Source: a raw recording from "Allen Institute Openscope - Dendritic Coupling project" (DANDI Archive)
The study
The authors image awake, head-fixed mice, free to run on a wheel, with a dual-beam two-photon mesoscope, recording two depths of visual cortex at once. Mice are habituated to Gabor sequences and natural movies, whose patterns are violated in later sessions. The collection was made to test whether coupling between apical dendrites and cell bodies depends on how well visual input matches predictions.

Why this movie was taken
It is one excerpt of many, not chosen for its content, from a session with reversed playback. Male mouse, 116 days old, Cux2-CreERT2;Camk2a-tTA;Ai93; GCaMP6f in layer 2/3 pyramidal neurons of V1 (brighter when calcium rises). Left: nominal 60 µm, aimed at apical dendrites (may include upper somata). Right: nominal 170 µm, aimed at cell bodies. Bright cells can ghost at the same spot in the other panel. Clip 0 to 50.12 s, 160 frames, about 0.32 s apart, each averaging 3 raw frames; motion-corrected and denoised; fixed contrast set separately per panel; scale not recorded. Movies: 0.8-9.8 s 'worms' reversed then forward; 10.8-19.8 s 'Touch of Evil' forward then reversed; 20.8-29.8 s 'Touch of Evil' reversed; 30.8-39.8 s 'worms' reversed; 40.8-49.8 s 'Touch of Evil' reversed then forward; blank between. Wheel record: running until about 17.5 s, then 0 cm/s.

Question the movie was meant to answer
Does fluorescence change in either plane, where and when, and does any change relate to the movies, their direction or running?

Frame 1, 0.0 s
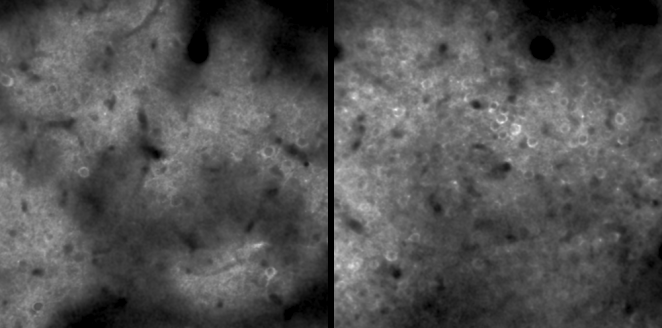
The cells here are layer 2/3 pyramidal neurons of mouse V1. Their apical dendrites climb toward the pia, where, in other work, feedback and local inputs arrive, while basal dendrites and somata collect more of the feedforward visual drive [PMC10860604]. Spikes and dendritic depolarisation open calcium channels, and calcium binding brightens GCaMP6f. By filming both depths while movies play forward or reversed, the experiment asks whether dendrites and cell bodies respond together when input departs from what the mouse has learned to expect.

At the deeper plane, many somata appear as rings because GCaMP fills the cytoplasm and is largely excluded from the nucleus. A group of brighter rings could be firing or could simply hold more indicator; one frame cannot separate these. The shallow plane is mostly fine neuropil, with most dendrites and axons too thin to resolve, though one beaded process is already bright. A few rings show that this plane also catches upper somata, so it is not a purely dendritic sample. Blood vessels lack indicator and stay dark; the round void at nearly the same place in both planes is probably one penetrating vessel.

The mouse is running before the first movie, so this is a blank-screen, locomoting state, in which V1 gain is often raised in other studies [PMC5030095].

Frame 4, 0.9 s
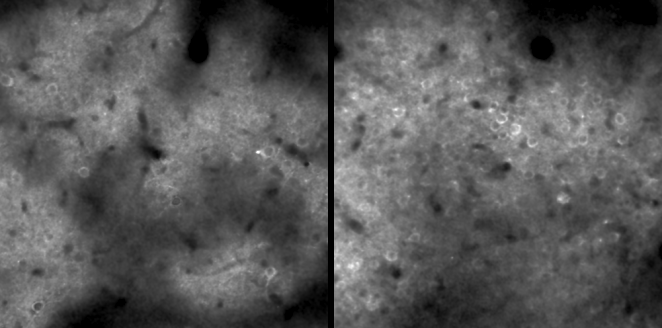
A few neurons take in calcium against a rising background: the diffuse neuropil signal climbs by roughly a tenth in both planes between 0.3 and 0.9 s, so many fine processes out of focus are probably becoming active together. In the deeper plane, one soma below the bright cluster starts to rise at 0.3 s, is bright by 0.6 s and stays so at 0.9 s. That fast rise fits a short burst of spikes opening voltage-gated calcium channels. In the shallow plane, the beaded process that was bright at the start fades by 0.6 s, while a compact spot beside a ringed soma flares at 0.9 s; it could be a thick apical dendrite cut in cross-section or the edge of a cell body.

Neither strong event has an obvious partner at the matching spot in the other plane, arguing against ghosts. The cluster's rings barely change, so their brightness probably reflects indicator load or sustained calcium rather than a new burst.

The deeper soma begins before the movie starts at about 0.8 s, so its burst is not an onset response; spontaneous and running-related firing remain possible. The neuropil rise and the shallow spot straddle onset and cannot be assigned.

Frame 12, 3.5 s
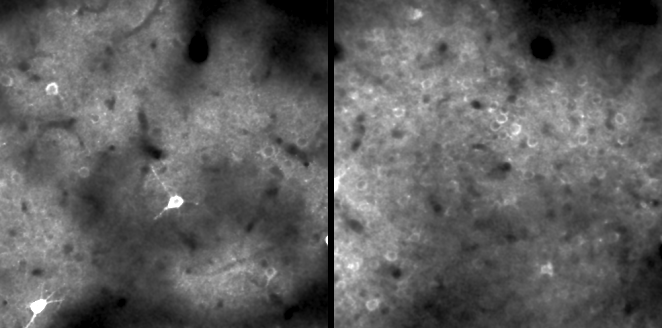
Several upper layer 2/3 neurons fire hard on top of a neuropil signal that stays raised after movie start, and each follows its own time course. In the shallow plane, one ringed soma brightens from 1.3 s, peaks around 2.2-2.5 s and fades; another upper soma flares at the same peak. Two others strengthen from 1.9 s and stay bright at 3.5 s, with calcium signal in their proximal dendrites. Because GCaMP6f decays within about a second after brief bursts, these two probably keep firing; backpropagating spikes could explain the lit dendrites. A source at the tissue edge follows them, rising from 2.8 s and strongest at 3.5 s.

The flare seen at 0.9 s lengthens into a short process at 1.3 s, favouring a dendrite. Another dendrite-like segment flashes then, before the soma beside it brightens, and fades as that soma rises, so it probably belongs to another cell.

Deeper somata light up more briefly. One beside the matching spot of the lower sustained cell fires at 1.3 s, about 0.6 s before it, so that signal is a separate cell; the faint signal under the central cell may be a ghost. The staggered onsets follow movie start, but running continues and one presentation cannot establish visual drive.

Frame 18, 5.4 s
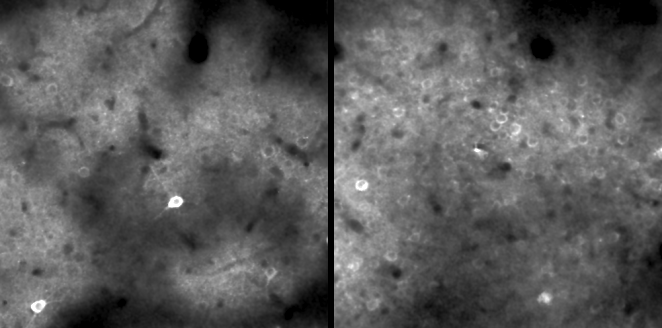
A broad surge of calcium sweeps both depths at 3.8-4.1 s, and then activity subsides. The diffuse neuropil rises to about 17-18% above its usual level in the shallow and deeper planes together, and many small sources appear within the same two frames. A shared visual or arousal-linked input could recruit so many processes at once; slight axial movement of the brain during running could add to it.

The two sustained upper neurons ride through the surge. Both somata stay bright past 4 s, then their dendrites dim and the dark nuclei reappear by 5.4 s. Calcium is probably being pumped out as spiking slows. Thin dendrites can clear faster thanks to their high surface-to-volume ratio, though their weaker signal would also vanish sooner. The edge source, strongest at 3.5 s, fades by about 5 s.

In the deeper plane, a three-lobed source peaks at 3.8-4.1 s and fades by 5 s, just as a neighbour below it rises. One ring in the bright cluster flares at 4.1-4.4 s, then returns to its earlier level, which fits high resting indicator load with room to signal activity. Another soma and a small structure beside a vessel light up from 5 s. A faint star-shaped signal under the central shallow neuron fades with it, strengthening the ghost reading.

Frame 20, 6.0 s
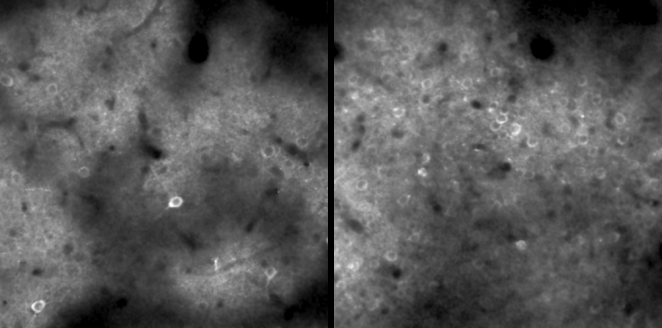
Firing moves on to a new set of neurons as the previous ones go quiet. In the deeper plane, three sources active at 5.4 s (the soma at the medium-bright edge, the lower soma and the structure beside a vessel) lose most of their signal by 5.7 s and are near baseline by 6.0 s. A drop this fast fits GCaMP6f unbinding calcium after a short burst. The two upper neurons fade more slowly over the same interval, probably because spiking is tapering off or because more calcium remains to be cleared.

At 6.0 s, two neighbouring deeper cells and another farther down light up together. They could share input, but one frame allows coincidence.

In the shallow plane, a short upright process brightens at 5.7 s and holds at 6.0 s with no bright soma attached. The three-lobed deeper source almost beneath it has already faded, so the process is not simply following that cell; it is probably a dendrite of a cell outside the plane. Its calcium could come from backpropagating spikes or local synaptic input. A thin beaded line, perhaps an axon or dendrite, appears only at 6.0 s. Nothing here ties these changes to movie direction.

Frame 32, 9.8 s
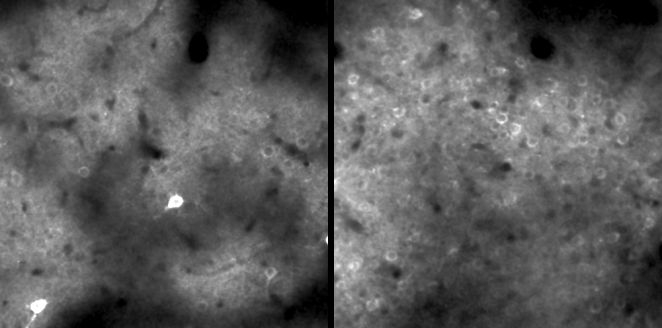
The same two upper neurons fall quiet and then fire hard together again. Their calcium drains slowly until both are faint rings at 8.5-9.1 s, but by 9.8 s both somata and their proximal dendrites are far brighter than at 6.0 s. Such a jump within about 0.6 s fits high-frequency bursts with backpropagating spikes, and the neuropil rises modestly at the same time. The shallow source at the tissue edge, which followed the pair after movie start, now leads it: it is bright at 9.1 s and peaks at 9.5 s. A second edge source lit at 2.5 s also returns at about 8 s. This movie plays reversed then forward, so an inverted order is what neurons driven by particular frames would show when those frames come back in the opposite sequence. The flip time is not recorded, and chance remains possible.

Between these episodes, deeper cells carry the activity. One soma beside the penetrating vessel and another to its far side start by 7.3 s, peak at about 7.6 s, with a third cell and its process strongest at 7.9 s, then fall by 8.5 s. No clear shallow signal accompanies them, so they show no coupling at matching spots.

The short process and beaded line are gone by 6.6 s, so both signals were brief. The second burst falls near movie end while running continues, leaving offset and internal state possible.

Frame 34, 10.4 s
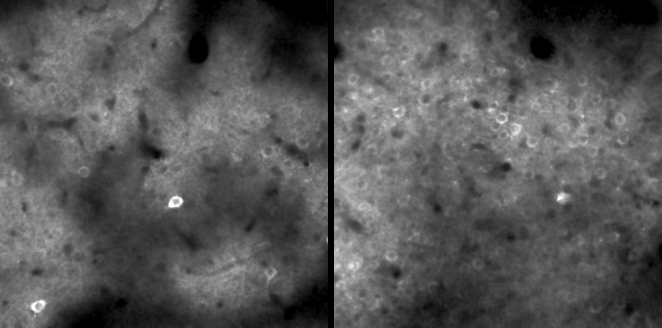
The screen has gone blank, and the two upper neurons are coming down from their burst together. Both somata are still strongly lit at 10.1 s. By 10.4 s their dark nuclei have reappeared and the lower cell's dendrite has faded, so spiking has probably slowed or stopped while calcium is still being cleared from the somata. The shallow source at the tissue edge dims too. This quick onset of decline supports renewed firing, rather than slow clearance alone, as the reason the first episode lasted seconds.

One deeper neuron starts as the upper pair fades: part of it brightens at 10.1 s and most of the soma is lit by 10.4 s, fitting a fresh burst. It is the soma that lit at 0.6-0.9 s, also starting in the blank, so it may favour the absence of a movie or the change of screen; two spontaneous bursts are still possible, and the mouse is running both times. The matching shallow spot shows no clear rise, although a thin or slanting apical dendrite could be missed. Two deeper somata bright at 9.8 s have mostly faded.

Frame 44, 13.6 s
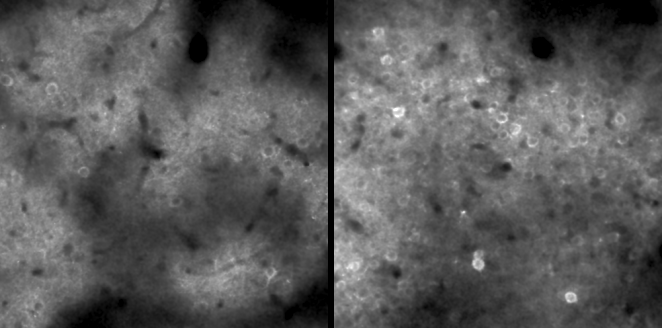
The upper pair falls silent and the deeper population takes over as "Touch of Evil" begins forward at 10.8 s. Both upper somata are back near baseline by 11.3 s, confirming that their burst ended around movie offset, and the deeper neuron that fired in the blank has also faded. The neuropil shows little rise at this onset.

Deeper cells then fire in succession. One soma and a process leaving it flare by 11.3 s and decay over the next two seconds. A fine beaded streak lights at the matching shallow site at 11.3-12.0 s. Its thin shape differs from the round soma, so it may be that cell's dendrite, although a ghost of its brightest parts is possible. The three-lobed source peaks again at 12.0 s, another soma at 12.9 s, and two touching cells are bright at 13.6 s. This staggering could reflect different preferred moments in the movie or spontaneous firing.

In the shallow plane, the upright process seen at 5.7 s reappears at 12.0 s, almost above the three-lobed source. It is clear at 12.6-12.9 s while the deeper signal has collapsed, and dimmer by 13.6 s. Its different shape and slower decay argue against a simple ghost. It also lit at 5.7 s after that source had faded, so an unrelated dendrite is at least as likely as that cell's own. A separate upper soma brightens modestly from 12.0 s.

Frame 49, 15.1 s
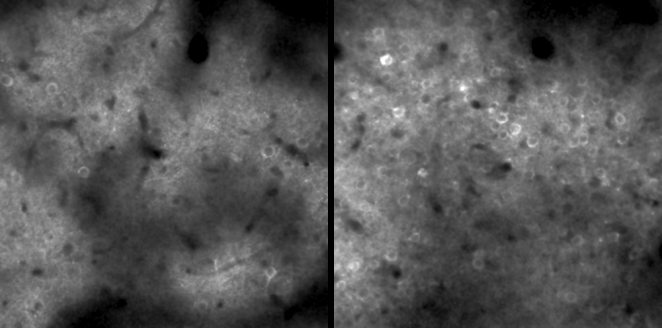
Firing passes from one deeper neuron to its touching neighbour, showing that adjacent cells keep their own timing. The lower soma is already losing signal by 13.9 s as the upper one, only dim at 13.6 s, rises. The upper stays bright through 14.2 s and is near baseline by 14.8 s. Slightly offset bursts would produce this, perhaps from different preferred movie moments or different spontaneous input. The lower-edge soma also fades. Two more deeper somata then fire: the one that peaked at 12.9 s bursts again from 14.5 s and stays bright at 15.1 s, and another rises more weakly at 14.8 s.

In the shallow plane, the upright process seen at 12.0-12.9 s brightens again by 14.2 s and is fading by 15.1 s. The three-lobed source beneath it is quiet this time, and no bright soma joins it, so it is more likely the dendrite of another cell, driven by backpropagating spikes or local input. The touching cells have no clear shallow partner.

If the movie's halves are equal, reversal comes near 15.3 s; these changes would precede it, during running.

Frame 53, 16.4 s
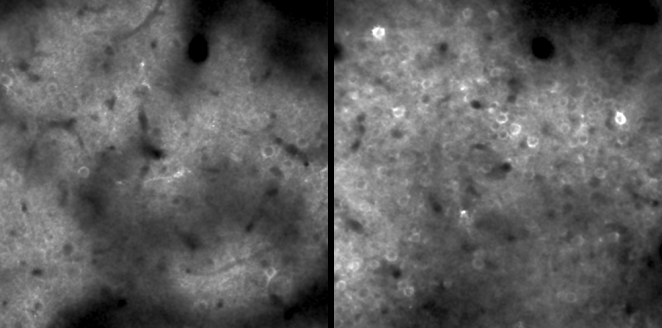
Deeper neurons and the neuropil of both planes surge together. The soma bright at 15.1 s is near baseline by 15.8 s, when another fires a short burst that collapses by 16.4 s. Two widely separated somata, one beside a vessel, and a small branching source lower down all rise at 16.1 s and strengthen by 16.4 s, while diffuse signal climbs from slightly below baseline to about 9% above it at both depths. So many processes rising at once suggests shared input.

If reversal comes near 15.3 s, a mismatch response could align them. However, one of these somata and the branching source had already brightened modestly at 13.6 s, before that point, along with other cells. Reversed playback would bring the same frames back in mirror order, so movie content explains the repeat without any surprise signal. Running continues, and arousal or tissue movement could contribute.

In the shallow plane, thin beaded processes near the central vessel are faint at 16.1 s and clear by 16.4 s, with a bright spot nearer the penetrating vessel. The beads could be varicosities on a labelled axon or unevenly active dendrite. No matching deeper signal of that shape appears, so a ghost is unlikely, but a slanting dendrite from a newly active cell remains possible. The upright process has faded.

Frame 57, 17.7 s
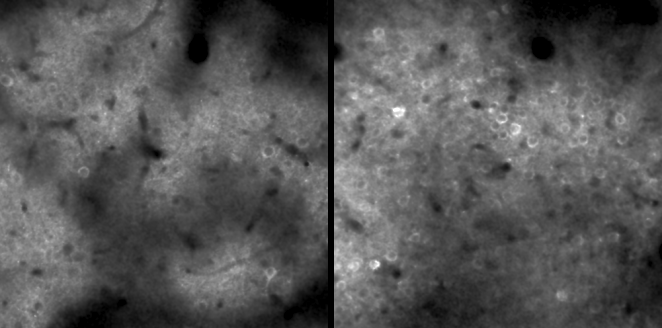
The surge shuts down, and a different deeper neuron takes over with a stronger burst. The far soma loses most of its extra signal by 16.7 s and nearly all by 17.0 s, while its partner near the tissue edge and the small branching source fade more gradually, until about 17.7 s. Their shared onset therefore ends in separate decays, probably because burst lengths differed. The neuropil peaks at about 11% above baseline at 16.7 s and is back to its resting level by 17.7 s.

The soma that flared at 11.3 s jumps again between 16.7 and 17.0 s, holds through 17.3 s and shows its dark nucleus by 17.7 s, fitting several spikes in quick succession, then calcium clearance. A lower soma brightens modestly by 17.3 s, and another is bright only at 17.7 s.

In the shallow plane, the beaded processes and bright spot dim from 16.7 s and are largely gone by 17.0-17.3 s. The streak that accompanied this soma's flare at 11.3-12.0 s stays dark, so if it is that cell's dendrite, dendrite and soma were not equally active in both bursts. Running stops near 17.5 s, after this burst and the neuropil's fall began, so stopping cannot have triggered either; the 17.7 s onset is too close to judge.

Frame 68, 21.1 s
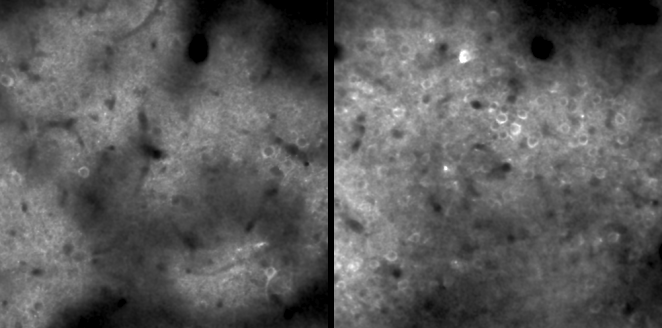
The deeper population quiets after the mouse stops running, and then cells and neuropil brighten just after the next movie starts. The strong burst decays through 18.3-18.9 s and the lower soma follows, while the cell bright only at 17.7 s is near baseline by about 18.6 s. Single cells still flare: one active at 16.4 s fires again by 19.2-19.5 s, and one active at 13.9 s peaks at 19.9 s. So running is not required for firing. By the blank at 20.5 s, both planes look quiet.

At 21.1 s, about 0.3 s after "Touch of Evil" begins reversed, diffuse signal has risen by about 5-7% in both planes. A deeper soma near the penetrating vessel lights up strongly with a compact spot, perhaps a neurite in cross-section, and a weaker source. In the shallow plane, the beaded process that was bright at 0.0 s flares; it is probably a dendrite. None has a clear match in the other plane, arguing against ghosts. With the wheel still, running cannot explain this timing. Visual onset is a good candidate, but one presentation cannot exclude coincidence or show direction selectivity.

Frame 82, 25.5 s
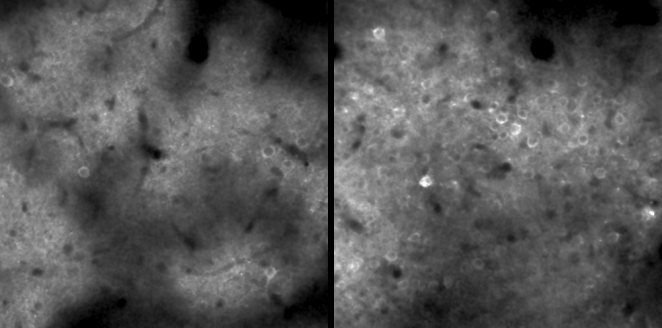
With the mouse still, reversed "Touch of Evil" drives or accompanies a dense run of brief bursts at both depths, on a neuropil signal that peaks about 10% above baseline near 21.8 s and settles by 25.5 s. The beaded dendrite peaks at 21.4-21.8 s. A thin process at the tissue edge then lights alone at 22.1 s. One ring in the bright cluster flares at 22.4-22.7 s so strongly that its dark nucleus is hidden, is a ring again by 23.3 s and is near its earlier level by 24.9 s. Such a large transient fits a high-frequency burst. Several other deeper somata are bright with it at 22.7-23.0 s, so the firing is partly grouped rather than strictly one cell at a time.

In the shallow plane, another short process peaks at 22.7 s, with a small deeper spot near its matching site and a nearby soma rising modestly; an upper soma with processes follows at 23.0 s. The deeper spot could be a slanting dendrite's continuation or a partial ghost.

A soma faintly lit at 23.3 s peaks at 24.0 s, when the edge process lights again, now with a deeper edge soma. The process having fired without that soma at 22.1 s makes their pairing as one cell doubtful. A neighbour fires at 25.5 s. Different movie moments or spontaneous input could set these times.

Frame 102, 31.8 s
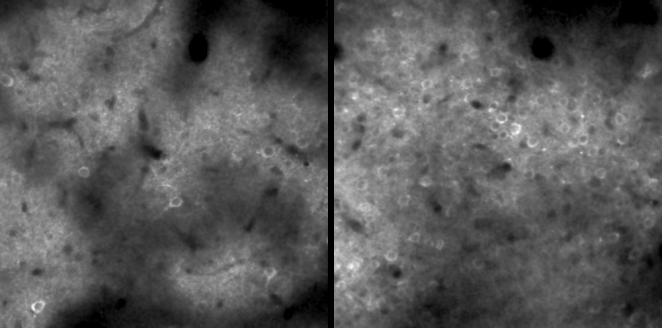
The deeper layer keeps handing off activity while the mouse stays still, and then upper neurons join in after "worms" begins reversed at 30.8 s. One deeper soma flares at 26.5 s and is quiet by 27.7 s, when a nearby cell and its short process light up and outlast it, returning to baseline by about 29.6 s. Another bursts at 27.1 s: it is the soma that rose modestly beside the short shallow process at 22.7-23.0 s, yet that process stays dark, so the two do not simply share spikes. A triangular soma fires at 29.6-29.9 s. The cell bright at 25.5 s fires again at 30.9 s, strongly enough to hide its nucleus, too close to onset to call visually driven.

At 31.2 s, the ringed upper soma and compact shallow spot that lit 0.1-0.5 s after the first "worms" onset light again, more weakly, with the deeper source that preceded the lower upper cell. By 31.8 s, the central soma with proximal processes and the lower edge soma brighten together. Both are at the sites of the earlier pair, and both rise about 1 s after onset, as before. Several cells keeping their order and delay, now without running, favours visual drive over coincidence. Both presentations were reversed, so direction selectivity is not shown.

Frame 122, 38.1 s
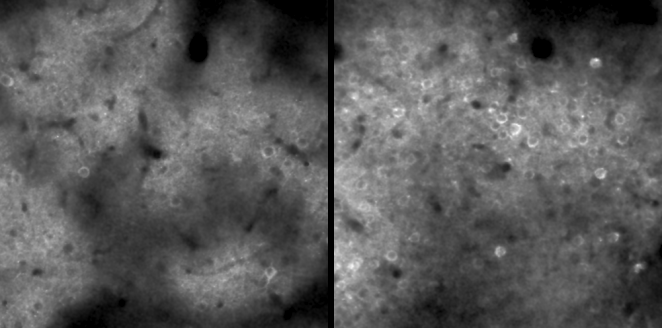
The central upper neuron turns its modest response into a powerful burst, then falls silent while deeper cells take over. Its calcium holds at a moderate level through 32.8 s, then by 34.0 s hides the nucleus and fills the proximal dendrites, probably from high-frequency spiking with backpropagation. The dendrites dim by 35.0 s, the soma is a weak ring by 35.9 s and it is barely visible by 38.1 s. The lower upper cell is also strong at 34.0 s but drops sooner, so the two share a rise, not an identical spike pattern. The edge source follows the pair again, peaking at 33.4 s, 2.6 s after onset compared with 2.7 s in the first "worms". The neuropil rises only about 6-8% at 34.0 s, less than half of the surge at the corresponding moment when the mouse was running. This fits higher gain during running, although repetition or arousal could also reduce the response.

The upright shallow process flares at 35.9 s, 5.1 s after onset compared with 4.9 s before, and again at 37.2 s, without an attached soma. Deeper cells fire separately: one bursts at 34.0 s and is quiet by 35.0 s, another peaks at 36.6 s. One near the tissue's side is active for much of 33-38 s, and by 38.1 s several scattered somata are bright together while the shallow plane is nearly quiet, so this activity has no visible dendritic counterpart.

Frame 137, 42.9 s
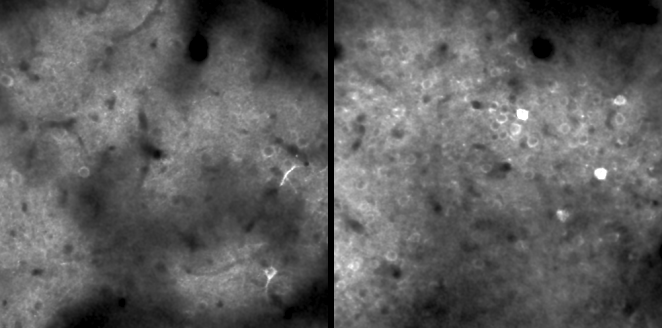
The deeper neurons fall quiet as "worms" ends, then reversed "Touch of Evil" brings back much of the firing sequence seen 20 s earlier. The scattered somata active at 38.1 s are largely at baseline by 39.1 s. In the blank, the deeper soma that fired around 0.6 and 10.4 s rises modestly again at 40.3-40.7 s; it was silent in the two blanks between, so any preference for a blank screen is unreliable.

After onset at 40.8 s, the beaded dendrite flares at 41.3-41.6 s and the edge process lights alone at 41.9 s, both at nearly the same delays as in the earlier reversed run. The same cluster ring saturates at 42.6-42.9 s, close to its earlier time, and the same short shallow process peaks at 42.9 s. Such ordered recurrence at both depths, with the wheel still, is strong evidence that movie content sets when these neurons and dendrites fire. In other work, V1 neurons respond to this film in sparse, well-timed episodes [PMC8397750]. Not everything repeats: a deeper soma that peaks at 41.3 s was quiet at the matching time.

The deeper soma near the short process saturates at 42.9 s, but the process is already lit at 42.2 s. Its shape and lead argue against a ghost, and it stayed dark when that soma fired at 27.1 s, so it probably belongs to another cell.

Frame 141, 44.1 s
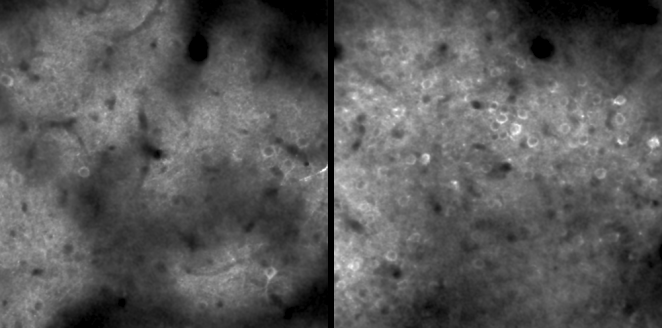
The cells that burst together at 42.9 s shut down, and the repeated sequence moves on to its next members while the mouse is still. The cluster ring and its strong companion regain dark nuclei by 43.2 s and lose most of their signal by 43.5 s, probably because spiking stopped abruptly. The short shallow process near the companion collapses over the same interval. Parallel decay alone does not make them one cell, since the soma has also burst at 27.1 and 37.5 s without the process. An upper soma and its processes, which followed the short process by one frame in the earlier reversed run, do so again at 43.2 s and fade by about 43.8 s.

Two deeper somata are bright at 43.5 s. One fades by 44.1 s as its immediate neighbour rises, another staggered hand-off. At 43.8-44.1 s, the deeper edge soma and shallow edge process light up together. Their offset positions and different shapes argue against a ghost. The same pair lit at 24.0 s, so both recur about 3.2 s into reversed "Touch of Evil", as does the soma that peaked at 24.0 s and now at 43.5 s. This favours visual drive at a repeated movie moment. It does not make the pair one cell, because the process fired without the soma about a second after onset in both runs.

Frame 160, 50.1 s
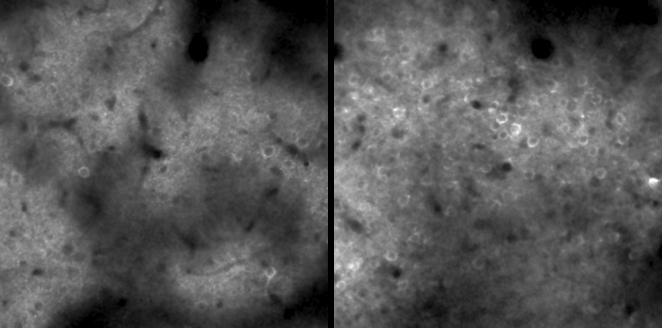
The edge pair fades, and single deeper neurons then fire in an order that still resembles the earlier fully reversed run. By 44.8 s the shallow process is nearly gone, while the deeper edge soma dips and brightens again at 45.1 s without it, before fading by 45.4 s. Soma and process therefore do not share every burst.

One deeper soma is bright at 46.0 s; the cell touching it, not the same one, lights at 48.2 s. At 47.3 s another hides its nucleus, then is a faint ring by 48.2 s, so its burst was brief. It is the companion that burst at 42.9 s, and the short shallow process stays dark again. The cells at 47.3, 47.9 and 48.2 s also fired at 27.1-28.1 s, with the same order and nearly the same delay from movie onset. If the movie turned forward at its midpoint, near 45.3 s, the frames at these times should differ. The flip may therefore come later; its time is not recorded. The shallow plane stays nearly quiet, and no surge like that at 16.4 s marks a reversal.

At 50.1 s, just into the blank, a deeper soma near the edge lights up without a shallow match. This could be an offset response or spontaneous firing. Across the clip, both planes change, repeated reversed movies recruit many of the same sites, and running is not required.

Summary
Layer 2/3 pyramidal neurons in V1 combine visual input, feedback and the animal's internal state. When they spike, calcium enters and GCaMP6f brightens. Here this produced sparse bursts, mostly lasting a second or two, with occasional field-wide rises of neuropil at both depths.

During "worms" reversed then forward, with the mouse running, two upper neurons fired from 1.9 s, faded by about 8.5 s and burst again at 9.8 s. A broad surge at 3.8-4.1 s lifted both planes by about 17-18%, and a smaller one peaked at 16.7 s during "Touch of Evil" forward then reversed. After the mouse stopped, reversed "Touch of Evil" brought a run of dendritic and somatic bursts (21-25 s).

When "worms" returned reversed, the same upper pair and several neighbours fired again at matching delays (31.2-34.0 s). When reversed "Touch of Evil" returned, much of its sequence repeated 20 s later (41.3-44.1 s). One deeper soma lit just after the last movie (50.1 s).

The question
Yes, fluorescence changes in both planes: somata and short processes in the shallow plane (5.7, 16.4, 31.8 s), mostly somata in the deeper one (6.0, 16.4, 50.1 s), plus neuropil in both.

Movie content probably sets much of the timing. Across the two "Touch of Evil" presentations that start reversed, activity correlates at about 0.6 in each plane, compared with at most 0.37 at other offsets. Sites and order recur: a beaded dendrite (21.4, 41.6 s), a cluster ring (22.7, 42.6 s), an upper soma (23.0, 43.2 s) and an edge pair (24.0, 44.1 s). The "worms" repeat is weaker but includes the upper pair about 1 s after both onsets. Two repeats each are still few. Neuropil rises clearly at the 0.8 and 20.8 s onsets, but little or not at the others.

Running is not needed for firing. Several "worms" responses and the neuropil surge were larger while running, which fits a gain change, but order and adaptation differ too. Direction is unresolved: every matched repeat began reversed, and flip times are not recorded.

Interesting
1. A sequence spanning both depths repeats with similar delays while the mouse is still. These neurons may each mark a preferred moment of the film; a shared internal sequence triggered by movie onset is the alternative. Confidence is high for the repeat, moderate for frame-by-frame drive. Starting the film from different frames would separate them.

2. Nearby shallow processes and deeper somata often part company. A short process fires at 22.7 and 42.9 s with a neighbouring soma, but stays dark when that soma bursts at 27.1, 37.5 and 47.3 s. An edge process fires alone at 22.1 and 41.9 s, then with an edge soma at 24.0 and 44.1 s. They may be different cells, or dendrites with local input. Confidence is high for the mismatch, low for its cause. A z-stack tracing each process would test it.

3. Activity may invert when playback does. In the first movie the upper pair leads an edge source (1.9, then 3.5 s), but the edge source leads at the end (9.1, then 9.8 s). Two deeper sources that rose at 16.1 s, near the possible reversal, had also fired at 13.6 s. Mirrored frames would explain this without a mismatch signal. Confidence is low. Many trials with recorded flip times would test it.

